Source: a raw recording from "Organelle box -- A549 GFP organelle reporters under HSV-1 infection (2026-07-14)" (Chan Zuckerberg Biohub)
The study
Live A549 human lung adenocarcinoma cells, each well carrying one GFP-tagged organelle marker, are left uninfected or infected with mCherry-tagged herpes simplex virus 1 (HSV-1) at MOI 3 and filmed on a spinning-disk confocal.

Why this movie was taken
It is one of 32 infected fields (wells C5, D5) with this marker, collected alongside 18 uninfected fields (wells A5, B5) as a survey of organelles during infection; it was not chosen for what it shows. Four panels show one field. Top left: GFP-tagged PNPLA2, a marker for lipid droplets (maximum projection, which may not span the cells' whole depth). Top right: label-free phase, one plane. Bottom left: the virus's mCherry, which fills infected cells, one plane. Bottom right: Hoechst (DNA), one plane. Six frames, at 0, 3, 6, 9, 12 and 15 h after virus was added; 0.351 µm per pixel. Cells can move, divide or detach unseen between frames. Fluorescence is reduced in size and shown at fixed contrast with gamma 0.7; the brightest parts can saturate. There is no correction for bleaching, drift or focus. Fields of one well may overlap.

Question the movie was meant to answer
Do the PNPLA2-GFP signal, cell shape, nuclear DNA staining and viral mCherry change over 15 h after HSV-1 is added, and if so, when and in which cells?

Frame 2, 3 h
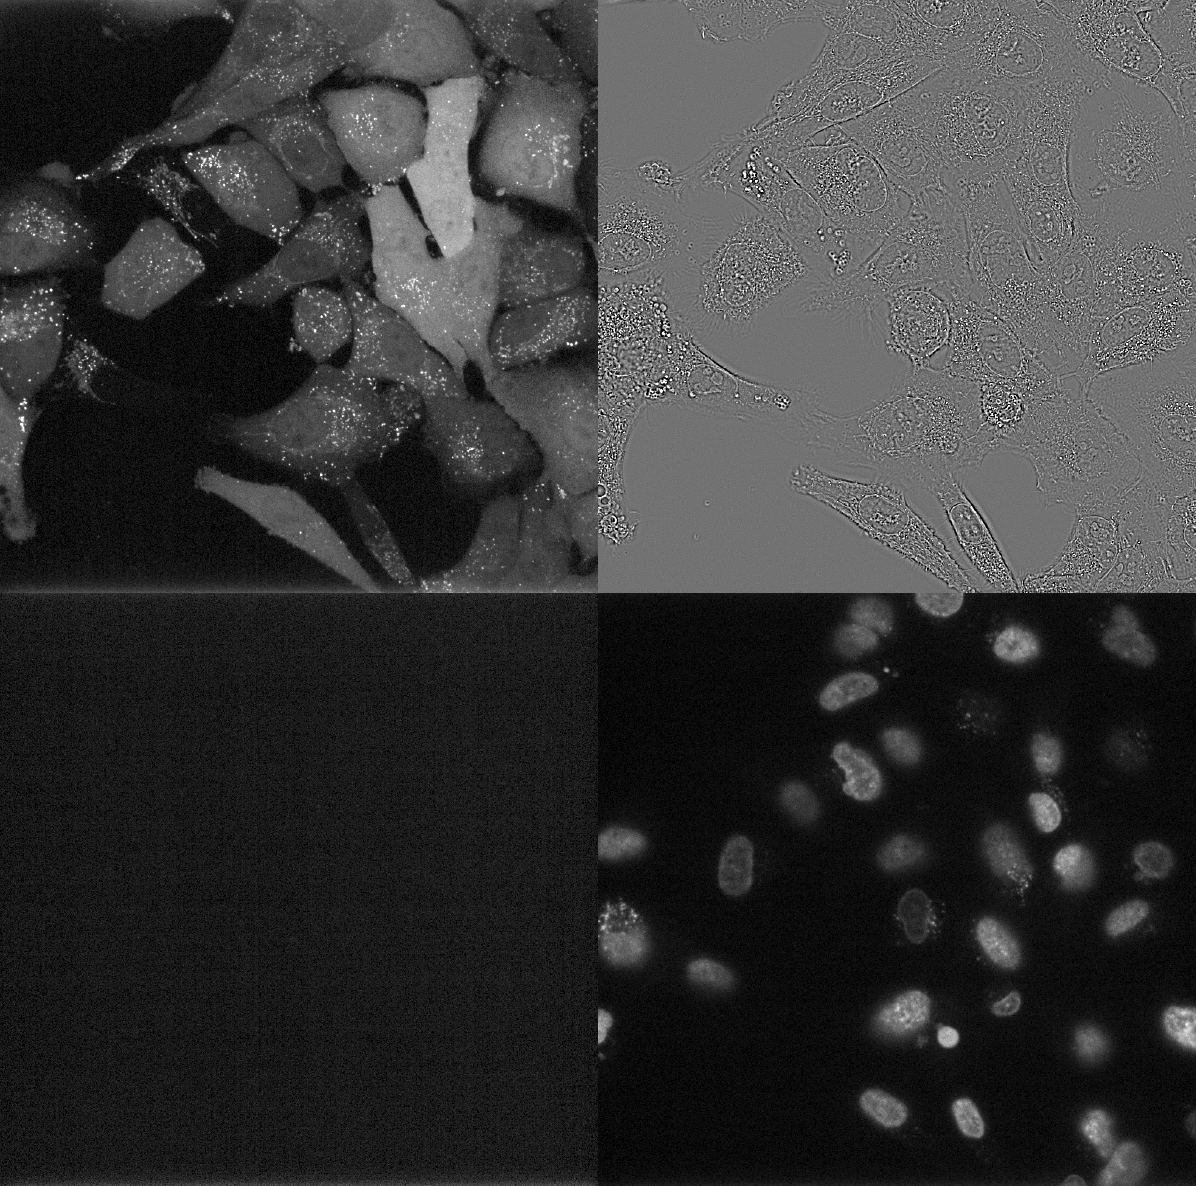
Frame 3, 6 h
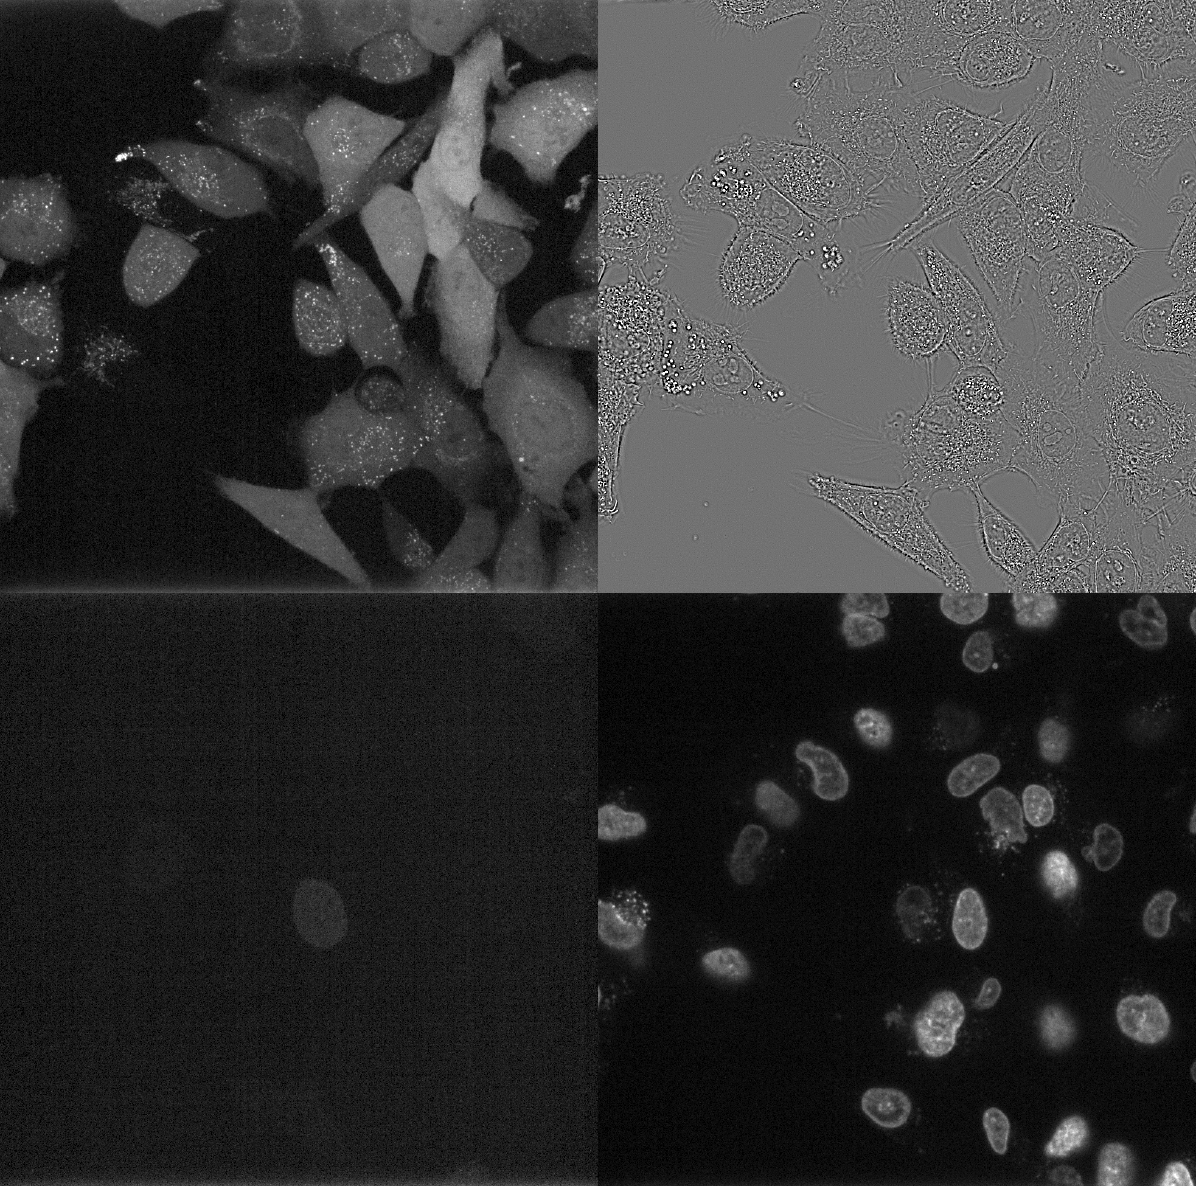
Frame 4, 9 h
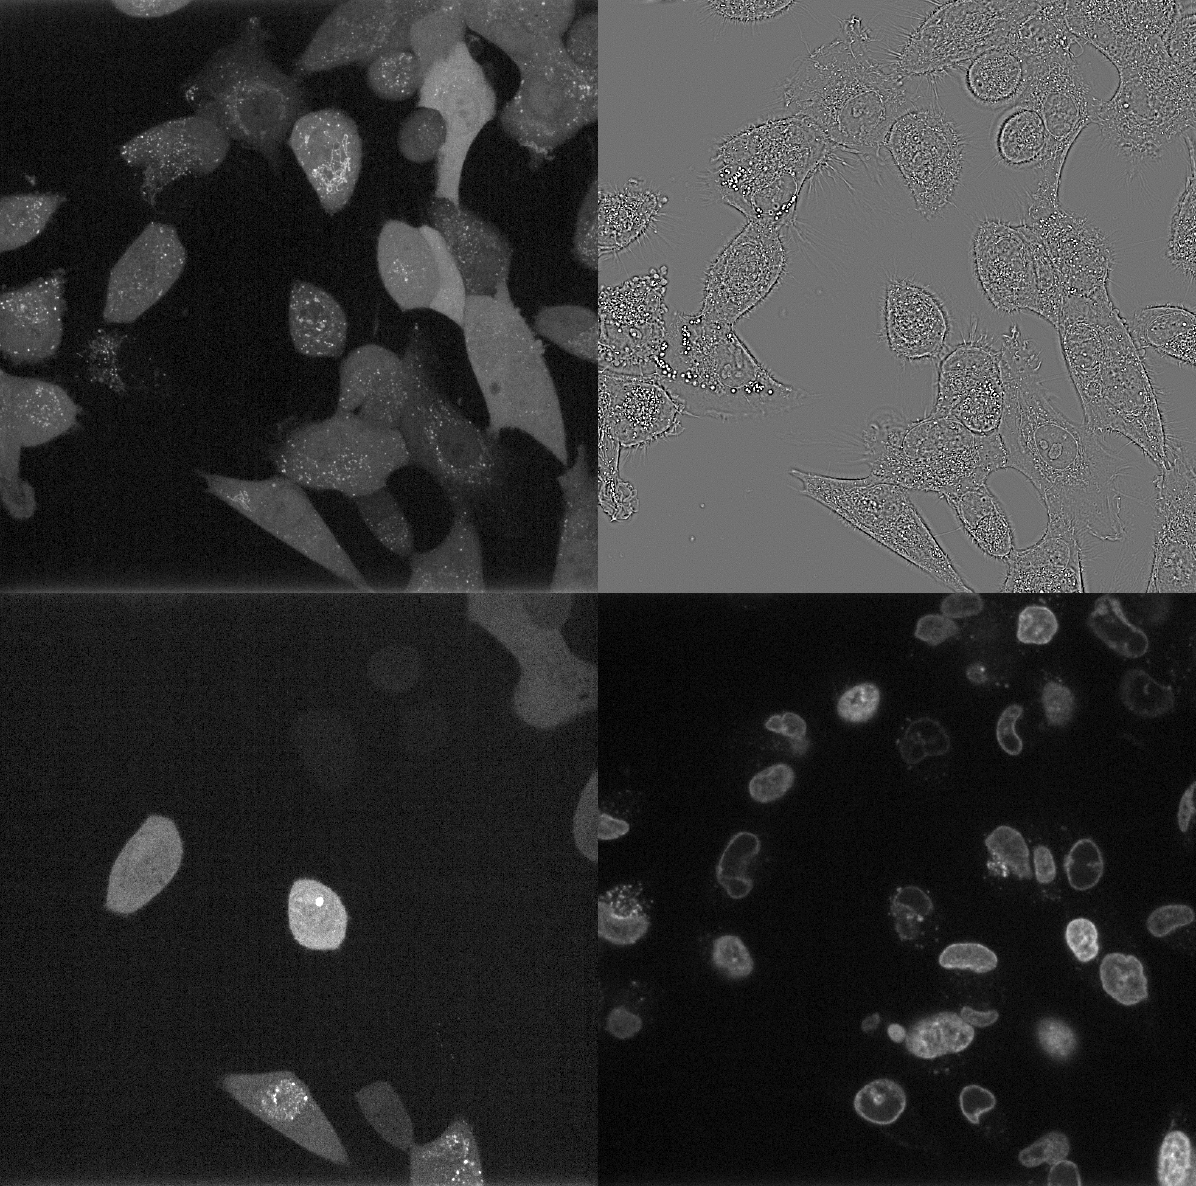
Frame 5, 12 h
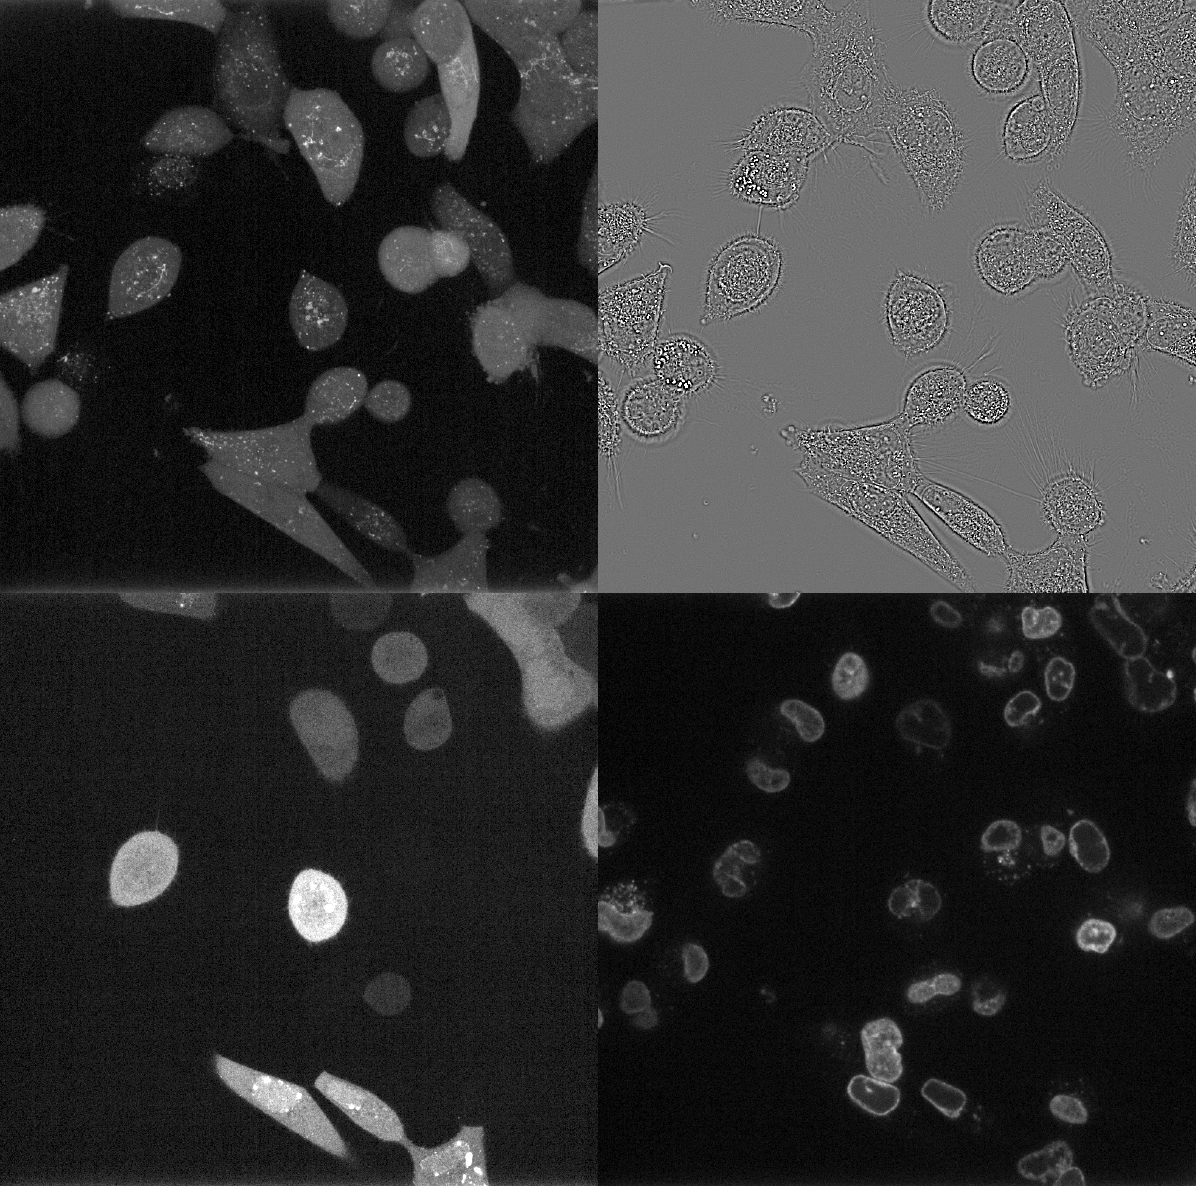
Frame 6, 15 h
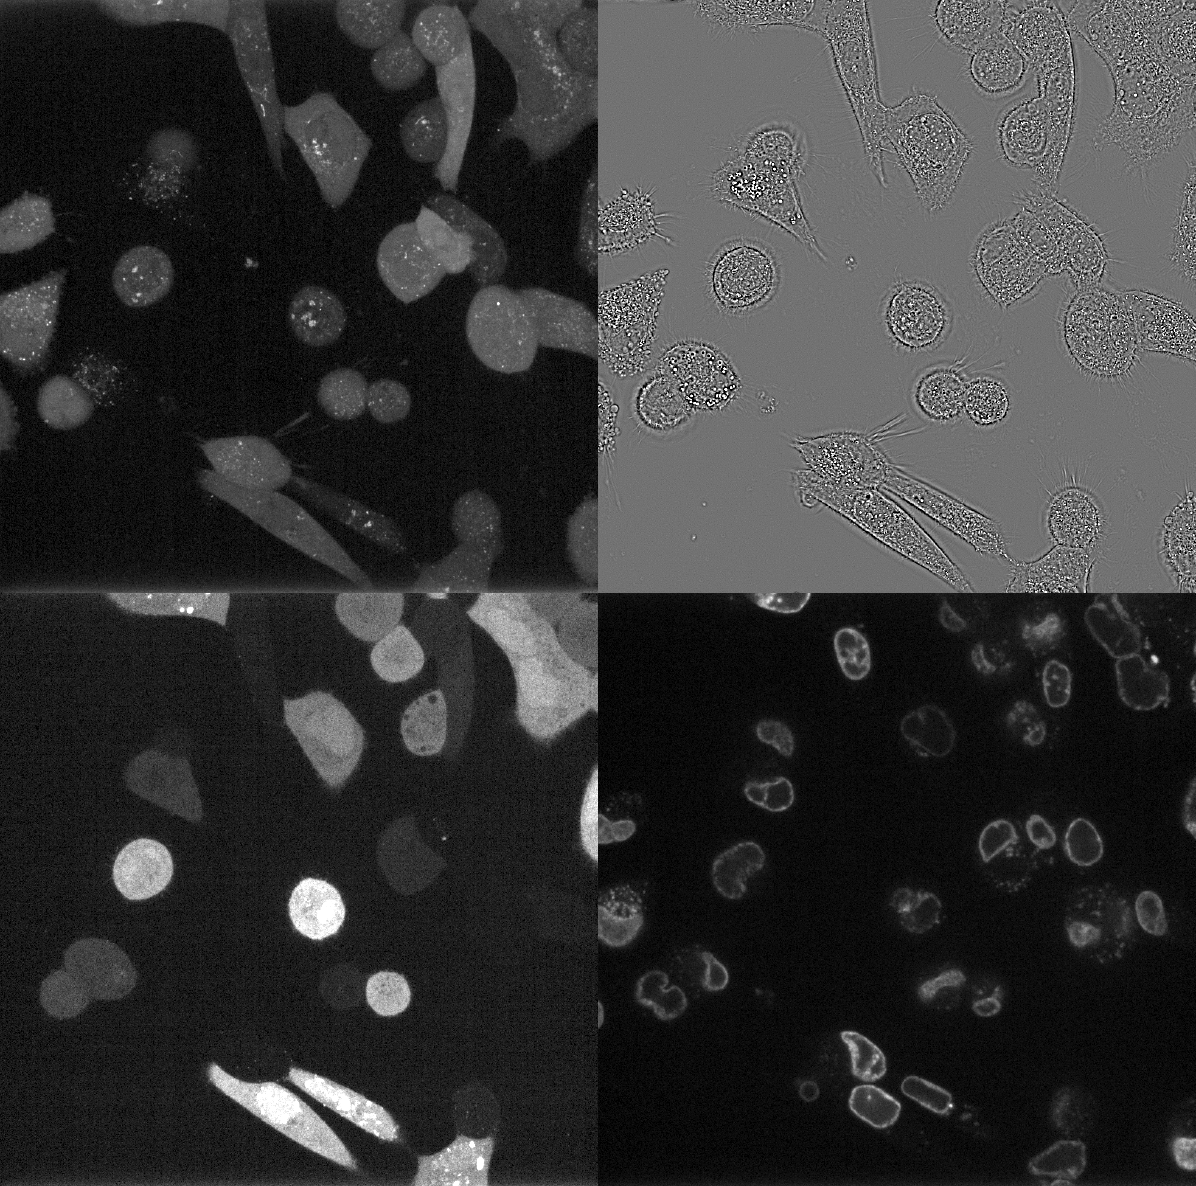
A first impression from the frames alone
PNPLA2 signal passes from fine puncta through threads or clumps to a few larger bodies, on a separate schedule in each cell. Seen: the upper cell has a tangled lipase network at 9 h that breaks into spots and strands by 12 h. The second positive cell has threads at 12 h and only a few spots in a rounded cell at 15 h. The first positive cell goes from fine puncta to coarse clumps to several large round bodies. Notes: similar threads and clumps recur in two other infected fields, with no comparable tangles in uninfected ones. Inference: this may be an ordered sequence (droplet clustering and fusion, lipase moving onto ER or another membrane, or lipase aggregation), timed by each cell's own infection rather than by the clock. The background does not predict a thread-like stage for a lipid-droplet lipase.

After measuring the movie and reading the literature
Fat-droplet enzyme forms threads in herpes-infected cells
In some lung cells filmed after adding herpes simplex virus, a tagged fat-digesting enzyme that normally sits in tiny dots briefly lies on bright threads or nets, often beside the nucleus, and in at least three cells it is later gathered into a few larger lumps; what the threads are is not known.

PNPLA2 (ATGL), the main triglyceride lipase, normally marks droplets as dots. What the threads are cannot be tested here: there is no membrane or neutral-lipid marker and GFP is a projection. The claim is therefore about shape.

The shapes are real. The cell above centre has dots at 6 h, a net at 9 h, strands and spots at 12 h and a few bodies at 15 h; its longest connected line goes 13, 73, 24, 19 px. The second positive cell has a thread at 12 h only. The first coarsens with no thread caught. Random spots of equal area cannot explain 3 of 5 tested thread cells, but could explain the other 2. That test does not cover droplets lined up on microtubules, so projection remains a partial rival.

Clear threads appear in 4 of 4 infected fields in two wells and 0 of 2 uninfected fields. In shuffled crops at 9-15 h, 14 of 64 infected and 0 of 63 uninfected were clear threads. Three cautions: adding doubtful crops gives 24 of 64 against 6 of 63; about ten cells supply the clear crops; and I had already seen the fields. An automatic count did not separate the groups.

The ordered sequence is only partly supported. I could follow dots, threads and then few bodies in 3 of 13 hand-picked cells; 3 showed no clear thread, one held threads and bodies together, and one reverted to finer spots. Thread frames occurred at mCherry levels from 34 to 151, so mCherry does not date them. The idea that each cell's infection sets the schedule is not shown.

Late large bodies overlap Hoechst signal outside the nuclear mask in about 19 of 70 cases at 12 h, against about 7% at shifted positions, but not at 9 h. Missed nuclear lobes could cause this, so I do not build on it.

My leading reading, at about 35%, is early secretory membrane: ATGL travels by ERGIC and GBF1/COPI (PMC3138737), has been found at the Golgi (PMC7078302), and HSV-1 fragments the Golgi (PMC7948757). Mitochondria, which HSV-1 makes long and branched, ER, aligned droplets and tagged-protein aggregation remain open. Infected wells also had more rounded, sparser cells, so a viral cause is inferred.

No paper accompanies the record. The nearest opened paper, PMC9262197, reports early droplet enlargement, late Golgi dispersal and branched mitochondria. Left as new is a lipase seen on threads in infected cells; my searches found no such report.

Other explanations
1. Rows of separate droplets merged by projection and resolution (about 20%). Against: 3 of 5 thread cells beat random layouts. For: 2 of 5 do not, and the null does not model droplets lined up on microtubules.
2. Mitochondria (about 18%). For: HSV-1 makes them long and branched (PMC9262197; PMC7948757). Against: threads are often local and usually gone or much reduced one frame later.
3. ER or nuclear-envelope label (about 12%). For: faint reticular label exists in uninfected cells. Against: infected threads look brighter and sharper, by eye.
4. Aggregation of the tagged protein, or lysosomal/autophagic deposits (about 15%). Weak support: large bodies outside the nuclear mask overlap Hoechst signal in about 19 of 70 cases at 12 h and 11 of 49 at 15 h in infected fields (shifted positions about 7-8%), but only about 3 of 70 at 9 h, no more than shifted positions. Uninfected 9-15 h: about 3 of 416 (counts rounded from fractions). Missed nuclear lobes, micronuclei or a different plane could produce this, since bodies lie near nuclei and shifted positions also score higher in infected fields.
5. Cell rounding, lower density and well differences in infected wells: not separable here; uninfected rounded cells were too few.
6. mCherry bleed-through: unlikely; mCherry is smooth where threads are and almost absent at the 9 h net.

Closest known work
Nearest: PMC9262197 (opened), HSV-1 cryo-soft-X-ray tomography. Same: organelle remodelling staged by cell; droplets transiently larger early; Golgi dispersed late; branched mitochondria. Differs: no ATGL result or lipase threads in the passages read; enlarged droplets are early, our bodies late. Left as new: the lipase seen on threads in infected cells.
PMC7948757 (opened): live timestamp HSV-1 with organelle markers. Golgi compacts then fragments; mitochondria form networks. No lipase result in the passages read.
PMC3138737 (opened): ATGL binds GBF1; ERGIC/ER-exit-site route to droplets. No virus.
PMC7078302 (opened): ATGL at the Golgi, GRASP55-dependent droplet targeting. No virus.
PMC8280141 (opened): HSV-1 raises droplet number at 8 h in astrocytes; not lipase location.
PMC7316345 (not opened): ATGL in hepatitis C virus assembly.

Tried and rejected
Automatic thread count: failed as a discriminator; dense droplet clusters in uninfected cells score as threads. I then used shuffled galleries.
Random-spot null: 2 of 5 thread cells not distinguishable from chance.
mCherry as a clock: rejected.
Strict three-stage order in every cell: not shown; full run in 3 of 13, one cell reverses.
Late bodies as Hoechst-positive compartments: weak; absent at 9 h and open to mask error, so left out of the main claim.
Not testable here: membrane identity, untagged protein, 3D continuity (projection only), and the 3 h gaps. Identity of the D5_14 bottom cell from 6 to 9 h and of neighbours in D5_5 is uncertain.

